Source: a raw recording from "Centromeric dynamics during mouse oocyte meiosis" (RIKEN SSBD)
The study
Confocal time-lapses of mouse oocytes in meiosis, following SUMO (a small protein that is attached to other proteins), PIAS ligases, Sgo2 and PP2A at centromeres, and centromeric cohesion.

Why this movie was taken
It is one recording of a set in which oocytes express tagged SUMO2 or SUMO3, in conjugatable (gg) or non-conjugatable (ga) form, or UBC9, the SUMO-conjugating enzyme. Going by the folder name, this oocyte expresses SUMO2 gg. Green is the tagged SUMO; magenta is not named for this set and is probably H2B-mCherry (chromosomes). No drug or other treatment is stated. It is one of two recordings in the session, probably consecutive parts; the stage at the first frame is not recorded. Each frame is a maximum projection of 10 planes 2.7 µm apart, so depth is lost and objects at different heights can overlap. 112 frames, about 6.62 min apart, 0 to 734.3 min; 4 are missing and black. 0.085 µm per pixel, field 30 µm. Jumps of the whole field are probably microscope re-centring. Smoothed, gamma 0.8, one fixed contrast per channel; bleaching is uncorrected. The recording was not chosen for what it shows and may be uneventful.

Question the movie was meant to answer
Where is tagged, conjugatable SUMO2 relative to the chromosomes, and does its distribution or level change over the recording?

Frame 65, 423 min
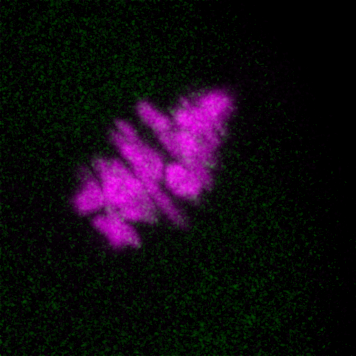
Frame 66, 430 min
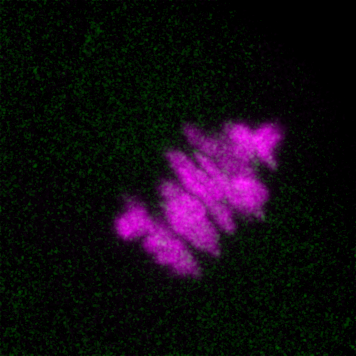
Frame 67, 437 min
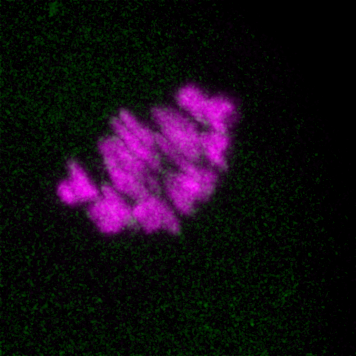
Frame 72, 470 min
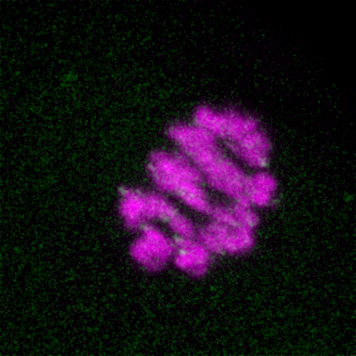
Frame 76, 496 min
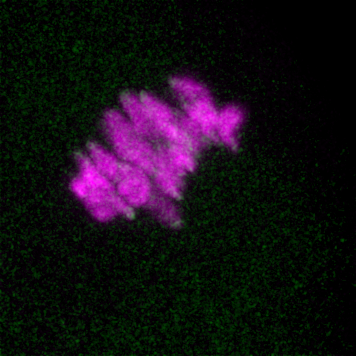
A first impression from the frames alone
SUMO2 builds up on bivalent ends during a long metaphase I and levels off just before anaphase. Plate geometry is roughly stable, yet SUMO2 excess on chromosomes rises about fourfold from about 410 min to the last frames before anaphase, while H2B barely changes (measured in the notes). It first appears as weak tips, then as repeated caps on both faces, and stops rising from about 569 to 595 min, shortly before separation at 602-609 min. Bivalents were already stretched before the rise, so stretch alone does not explain it. Inference: ligase/protease balance at pericentromeres shifts with time in metaphase, perhaps linked to anaphase competence. Greater reporter expression, a shallower spindle or better alignment could contribute.

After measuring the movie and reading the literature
SUMO2 builds up on chromosomes before first division
In 2 of 2 mouse oocytes with usable SUMO2 recordings, the small protein tag SUMO2 increased on the chromosomes before the first division, strongly in one and weakly in the other, but it did not clearly level off and its cause is untested.

No recording here separates SUMO conjugation from reporter supply, so cause is untested. There is no SUMO2 ga oocyte held late in metaphase I, no centromere marker and no z-stack.

What is seen: tagged SUMO2 on chromosomes rises before anaphase I in 2 of 2 long SUMO2 gg oocytes. In the main one, excess goes from 5.7 to 27.6 with integrated H2B unchanged. In L21 it goes from 0.7 to 4.3. One of one ga oocyte shows no excess before anaphase, but it carries SUMO3 and divides before 410 min.

Could processing make it? Saturation and black clipping do not. Simulated maximum projection does not turn a background change into excess, but it hides weak signal, so the fivefold figure is probably too large. Compaction is unlikely: signal was still low when the plate was already compact.

Two details of the first reading change. Levelling off is not shown: integrated signal rises as fast in the last 40 min as at the start. Location is unresolved: plate profiles show an equal relative rise in the middle and at the faces, yet the only isolated chromosome measurable at frame 92 is labelled at one end, and caps are visible. Overlap probably hides end labelling in the plate.

Cause: I put 50% on a real gain in chromosome-bound SUMO2 and 38% on reporter supply. For the first, the chromosomes carry 4.5 times more SUMO2 late than at 60-200 min at similar cytoplasmic green, and in main they lead the cytoplasm by 40-60 min at half-rise. Against it, the first 20 min already show excess 16.5 at similar cytoplasm, so versus that window the gain is only 1.7-fold; L21 shows no lead; and cytoplasm turns up near the same time.

Timing: fitted onset is 397-415 min in main and 404-408 in L21, although a threshold puts main at 423-450. The lead to anaphase differs, about 190 against 50 min. This speaks against a fixed countdown to anaphase, but two oocytes cannot establish an elapsed-time switch.

The nearest paper opened, PMC11496499, already shows SUMO-2/3 on metaphase I chromosomes in fixed mouse oocytes. PMC6679583 shows a live SUMO rise in worm oocytes after anaphase onset. What remains new is a graded pre-anaphase rise in two mouse oocytes. The source paper could not be opened and may already plot it.

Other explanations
1. Growing supply of tagged SUMO (continued translation of injected mRNA, inferred) with slow or high-affinity conjugation: about 38%. For: cytoplasm turns up near the same time in both gg oocytes, simultaneous in L21, and rises in ga. Against: 4.5x at similar cytoplasm against 60-200 min; lead in main.
2. Depth or 488 attenuation: about 8%. For: cytoplasm dips and recovers in main as the cell edge enters the field. Against: H2B flat; excess stayed near 6 while cytoplasm fell threefold.
3. Instrument step: about 2%. For: similar onset time in two positions. Against: a ramp; ga cytoplasm flat around 41 at 377-456 min.
4. Maximum projection, clipping, plate overlap as main cause: about 2%. These distort fold and location, but simulated background change does not create excess, and excess was still near 6 when the plate was already compact at 370-410 min.
5. Strictly end-located gain with plateau (first reading): plateau unsupported; end location supported by 1 of 1 isolated chromosome and by caps, not by plate profiles. Unresolved in projection; this is about place, not cause, so it has no share of the total.

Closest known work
Nearest opened: PMC11496499: fixed mouse oocytes, SUMO-2/3 on chromosomes at pre-MI, MI and anaphase I. Same: place and stage. Different: no time course inside metaphase I. Left as new: only a graded live rise before anaphase, in 2 oocytes.
PMC6679583 (opened): live C. elegans oocytes, GFP-SUMO increases after anaphase onset in midbivalent rings. Same: live SUMO rise around division I. Different: worm, site, and after onset.
PMC9194678 (opened): SUMO at pericentromeric heterochromatin and gathering around chromosomes in mouse oocytes; no MI kinetics in passages read.
PMC5222697 (abstract only): SUMO/PIAS ring complex in worm oocytes. PMC8094117 (abstract only): shugoshin SUMOylation in yeast mitosis.

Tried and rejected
Plateau: unsupported. Whole-plate rise as proof that ends are not the site: withdrawn, because the isolated chromosome in frame 92 is end-labelled. Exact fold: not trusted, projection compresses weak signal. Onset to within a few minutes: not trusted, 388-450 across methods. Lead of chromosomes over cytoplasm: main only, not L21. The 3-SD cytoplasm onset in main (622 min) is meaningless because its baseline was falling. Per-frame tip/mid ratios were noisy. Saturation and zero-clipping: do not produce the rise.

